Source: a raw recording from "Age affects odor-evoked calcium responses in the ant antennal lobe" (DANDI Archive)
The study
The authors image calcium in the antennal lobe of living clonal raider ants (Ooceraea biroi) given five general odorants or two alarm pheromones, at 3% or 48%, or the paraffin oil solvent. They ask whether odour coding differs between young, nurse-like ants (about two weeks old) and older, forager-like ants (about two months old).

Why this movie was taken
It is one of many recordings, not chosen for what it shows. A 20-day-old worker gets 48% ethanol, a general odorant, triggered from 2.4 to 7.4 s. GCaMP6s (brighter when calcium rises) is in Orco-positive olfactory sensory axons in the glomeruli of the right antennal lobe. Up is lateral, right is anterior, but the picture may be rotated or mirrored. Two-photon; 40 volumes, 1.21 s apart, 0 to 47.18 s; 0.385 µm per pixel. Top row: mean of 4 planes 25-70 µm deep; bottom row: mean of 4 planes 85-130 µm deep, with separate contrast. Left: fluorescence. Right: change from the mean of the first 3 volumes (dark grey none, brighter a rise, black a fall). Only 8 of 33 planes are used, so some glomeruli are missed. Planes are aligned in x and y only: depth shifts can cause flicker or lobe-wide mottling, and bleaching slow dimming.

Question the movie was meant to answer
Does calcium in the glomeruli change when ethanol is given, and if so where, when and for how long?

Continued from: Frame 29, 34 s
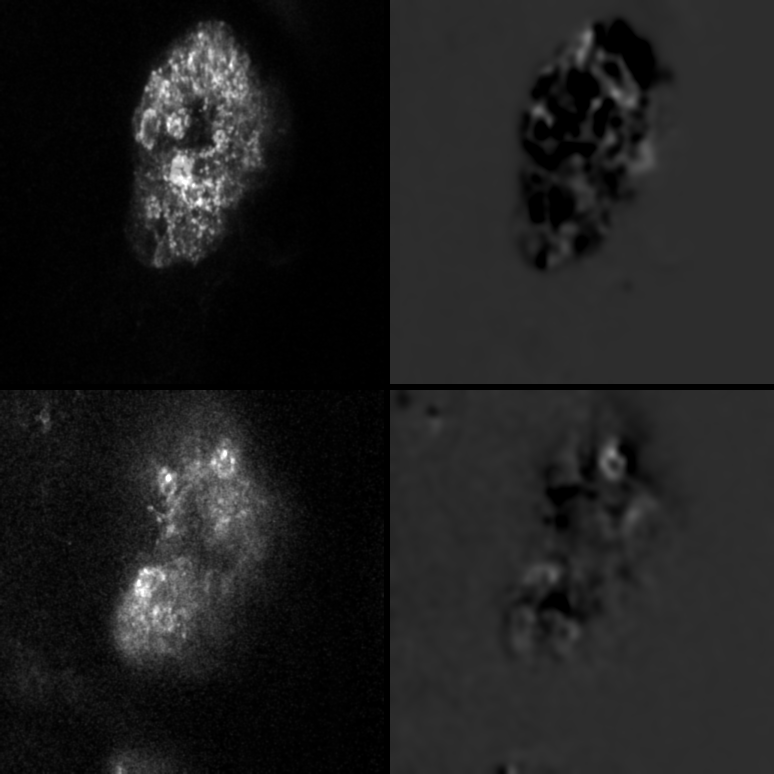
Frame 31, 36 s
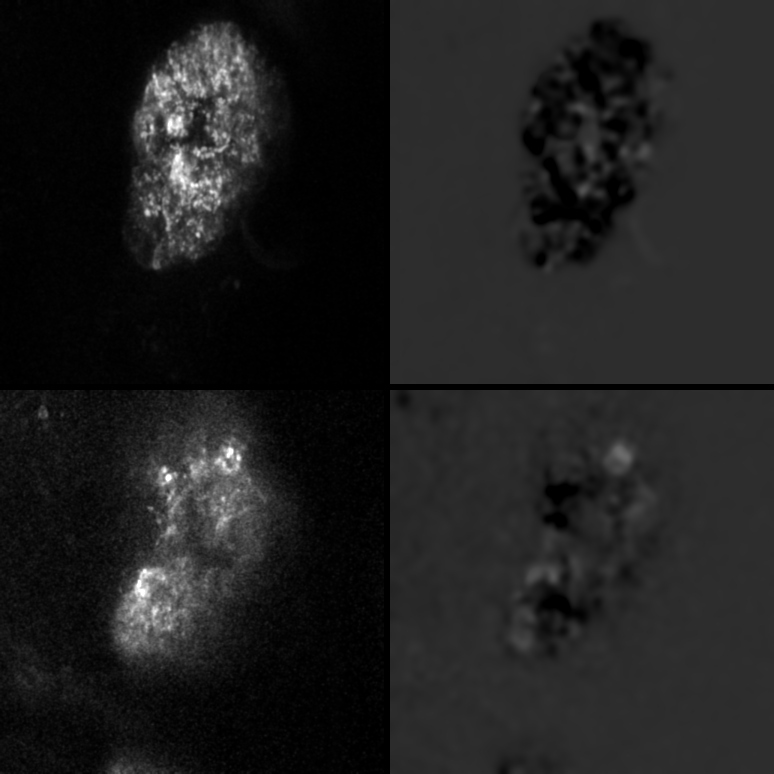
The ant's brain probably recoils from its second lurch, and the sensory axons show no credible ethanol response about 29 s after offset. The recovery is staged and closely resembles the one from 28 to 30 s, though a little quicker. First, the shallow glomerulus medial to the central gap turns from ring to solid and the rise inside the lateral-anterior edge fades. One volume later the lateral tip broadens, the strong edge fall breaks up, and falls again form a band across the medial neuropil.

Deeper, the two compact lateral falls strengthen again, while the lateral-anterior glomerulus's ring-shaped rise fills in and softens.

Shallow and deep terminals retracing the same sequence fits tissue following a repeatable path, perhaps driven by muscle contraction or haemolymph pumping, better than receptor types firing in turn. Two lurches about 6 s apart cannot establish a rhythm. The shallow falls remain widespread, so bleaching or lower resting calcium may contribute underneath.

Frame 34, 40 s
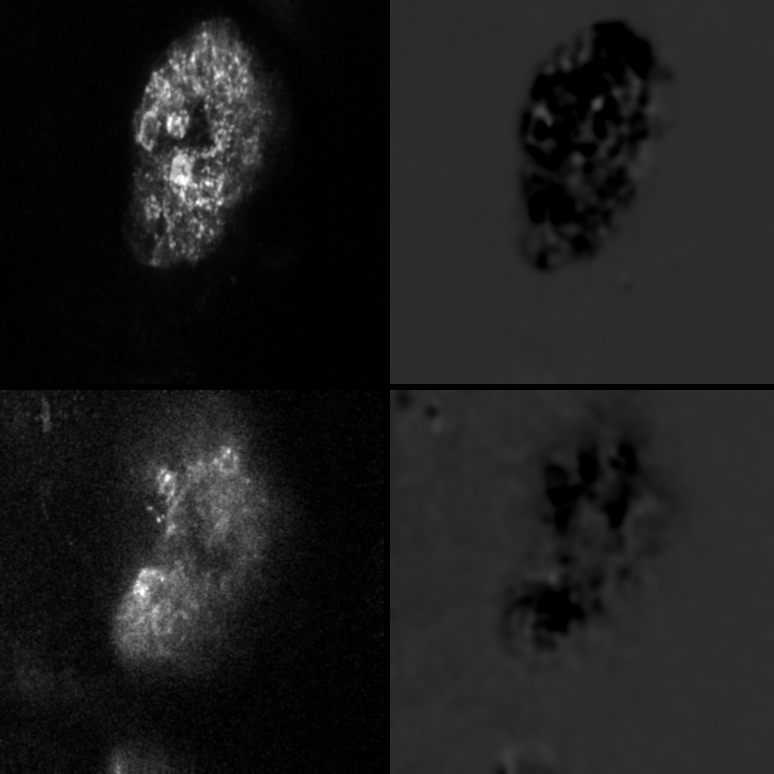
The ant's brain probably holds still for a few seconds and then lurches a third time, and the sensory axons show no credible ethanol response about 33 s after offset. Through 39 s the shallow falls and the deeper rises keep nearly the same pattern. Within one volume, the shallow lateral tip narrows beside a strong lateral-anterior fall, and the ring-like glomerulus on the posterior margin returns, as at 28 and 34 s.

The two depths are caught differently this time. The shallow neuropil is displaced only about 60% as far as at 28 s. Deeper, the lateral-anterior glomerulus switches from a rise to a fall, falls spread through the lateral group, and the rounded cluster loses most of its rises. Widespread inhibition could dim deep terminals together, but would not redraw the shallow anatomy in the same volume. The planes of a volume are scanned one after another, so a quick excursion can be sampled at a different moment at each depth; some tilt is also possible.

Three lurches about 6 s apart hint at rhythmic muscle contraction or haemolymph pumping, but two intervals are thin evidence.

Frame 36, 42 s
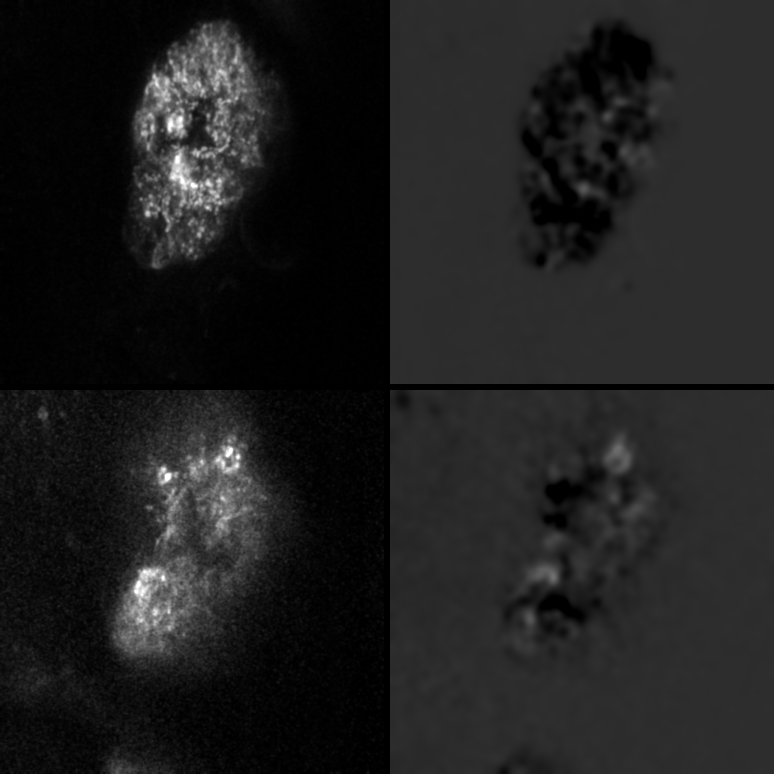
The ant's brain probably recoils from its third lurch, and the sensory axons still show no credible ethanol response about 35 s after offset. The deeper terminals recover first: by 41 s the lateral-anterior glomerulus has flipped from a fall to a sharp ring-shaped rise, the falls around it shrink, and the rounded cluster regains patchy rises, while the shallow neuropil stays about as displaced as at 40 s. One volume later that deep ring fills in and softens, the shallow posterior-margin ring gives way to granular terminals, and falls merge across the medial neuropil.

The order resembles the two earlier recoils, and the 41 s shallow pattern closely matches the one at 29 s. The third lurch therefore probably followed much the same path, with the volumes catching it at different moments. Rebound firing after inhibition could brighten the glomerulus, but would not restore its outline. The strong shallow lateral-anterior fall persists, so the return is incomplete.

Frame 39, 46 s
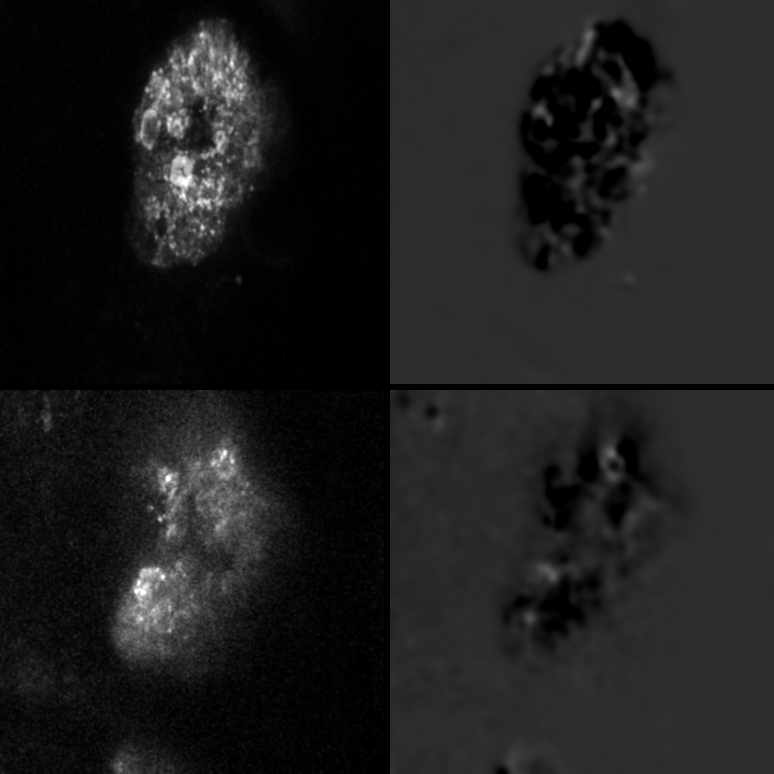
The ant's brain probably makes a fourth lurch, and the sensory axons show no credible ethanol response about 39 s after offset. Through 45 s the shallow pattern barely changes, but the deeper planes begin to move first: the lateral-anterior rise dwindles to a trace and falls spread through the lateral group. Within the next volume, the shallow lateral tip narrows, a strong lateral-anterior fall pairs with a rise just inside it, and ring-like glomeruli return on the posterior margin and medial to the central gap. Deeper, a small ring-shaped rise flanked by falls reappears.

Lurches at 28, 34, 40 and 46 s, each five volumes after the last and each redrawing similar anatomy, strengthen the case for a rhythm, probably from muscle contraction or haemolymph pumping. Sampling every 1.2 s could make a faster cycle look like 6 s, so its true rate is uncertain.

These late swings should not count as odour responses. The best candidate remains the shallow lateral rise, which built during ethanol and faded gradually by about 17 s; bleaching or lower resting calcium could still underlie the lasting dimming.

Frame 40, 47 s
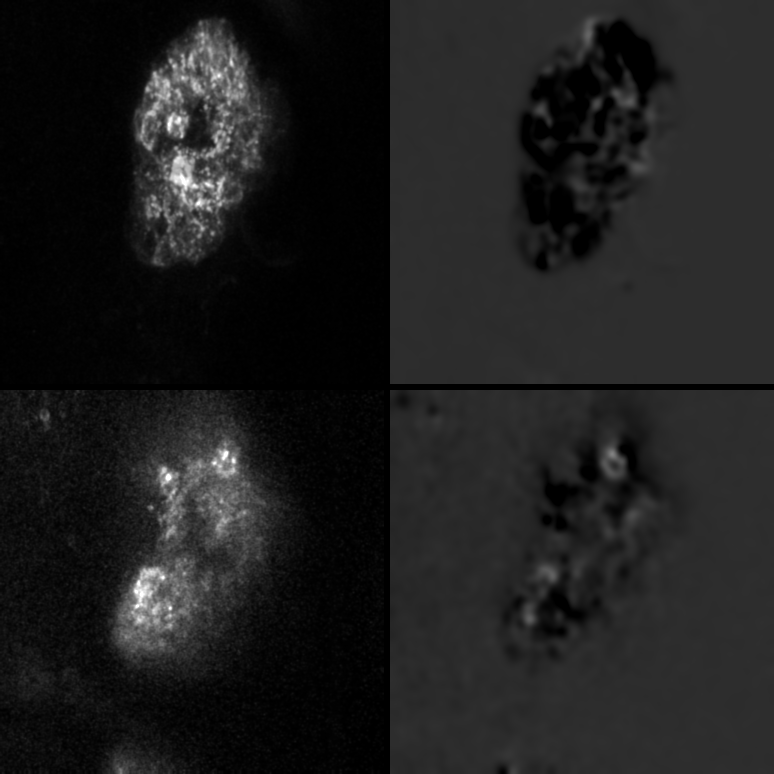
The ant's brain probably begins recoiling from its fourth lurch as the recording ends, with no credible late ethanol response in the sensory axons about 40 s after offset. In the shallow neuropil, the glomerulus medial to the central gap fills from ring to solid and the posterior-margin ring breaks into granular terminals, while the strong lateral-anterior fall persists. Deeper, the lateral-anterior glomerulus's ring-shaped rise grows and brightens as the surrounding falls shrink, and patchy rises strengthen in the rounded cluster. A rebound in firing could brighten deep terminals, but similar changes of outline followed the earlier lurches, favouring tissue moving through the planes.

Overall, ethanol probably raised calcium in lateral terminals at both depths, by up to about a third, from about 2.4 s after the trigger; the broader shallow rise lasted until 9-10 s after offset. A second ethanol recording of this ant repeated the lateral rise, its deeper counterpart and the small posterior-margin patch in the same places, while ethylpyrazine gave no lateral rise, so movement alone is an unlikely cause of those. The anterior-margin, medial and deep-cluster rises stay uncertain, and the lasting shallow dimming cannot be assigned to inhibition over bleaching or displacement.

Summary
Olfactory sensory neurons carry odour signals from the antenna into the antennal lobe, where axons sharing a receptor are thought to converge on one glomerulus. GCaMP6s reports calcium in their terminals, the signal that drives transmitter release; the partner neurons are not seen. The terminals were near rest until ethanol arrived, apart from a slow dimming that began before the odour. At 4 s no convincing response had appeared. By about 5-6 s calcium probably began rising in several shallow regions and one deeper lateral patch, and by 7 s the lateral rise had spread into a broad region about a third above baseline. It outlasted the odour, was about half its peak at 11 s, and had nearly gone by 17 s, probably through lingering odour or continued firing followed by calcium clearance and slow reporter decay. From about 8 s the tissue seems to have shifted in depth. Abrupt lurches at 28, 34, 40 and 46 s redrew glomerular outlines, while much of the shallow neuropil stayed below baseline. No convincing late odour response appeared.

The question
The answer is probably yes, for part of the lobe. Calcium rose in terminals at the lateral end, at both depths, from about 2.4 s after the trigger; the broader shallow rise lasted until 9-10 s after offset, though slow dimming blurs its end. The 6-8 s frames show it building in place, 11 s shows it weakening, and 17 s shows it almost gone. In a second ethanol recording of this ant, the lateral rise, the deeper lateral patch and a small posterior-margin patch returned in the same places, with the shallow lateral rise ending about 6 s after offset. Two other young ants given ethanol also brightened at the lateral end, whereas this ant given ethylpyrazine did not. The medial and deep-cluster rises did not recur with ethanol, and the anterior margin also brightened with ethylpyrazine, so these remain uncertain. The falls cannot be assigned to inhibition, because the redrawn anatomy at 28 s and later shows that movement changes the maps strongly, and every recording compared dims slowly. Individual glomeruli cannot be counted, and no solvent trial was compared.

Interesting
1. The lateral rise lasted well beyond the odour. Some receptor neurons may keep firing, or ethanol may linger around the antenna. In another ant, output neurons of the lobe also returned to baseline over several seconds after a one-second odour (PMC2841603). I am fairly confident in the persistence, but not in its cause. Antennal recordings with measured vapour, alongside repeated ethanol and solvent trials, would separate these.

2. The brain lurched every five volumes, about 6 s, late in the movie, perhaps from muscle contraction or haemolymph pumping. Movement is likely and not peculiar to ethanol, since a similar jump occurred late in this ant's ethylpyrazine recording. The rhythm is tentative, because slow sampling could alias a faster one, and small structures outside the lobe flicker from volume to volume from the start. Faster imaging with a calcium-insensitive marker, plus video of the body, would test it.

3. Several glomeruli looked ring-like at some depths, such as the one medial to the central gap at 28 s, which was solid at 36 s. Sensory terminals may line an outer shell around a core occupied by other neurons; in honeybees, sensory axons branch mainly in the outer regions of glomeruli (PMC4148592). I am fairly confident that the slice changed, but less so of the wiring. Fixed lobes with sensory axons and projection neurons both labelled would show it.

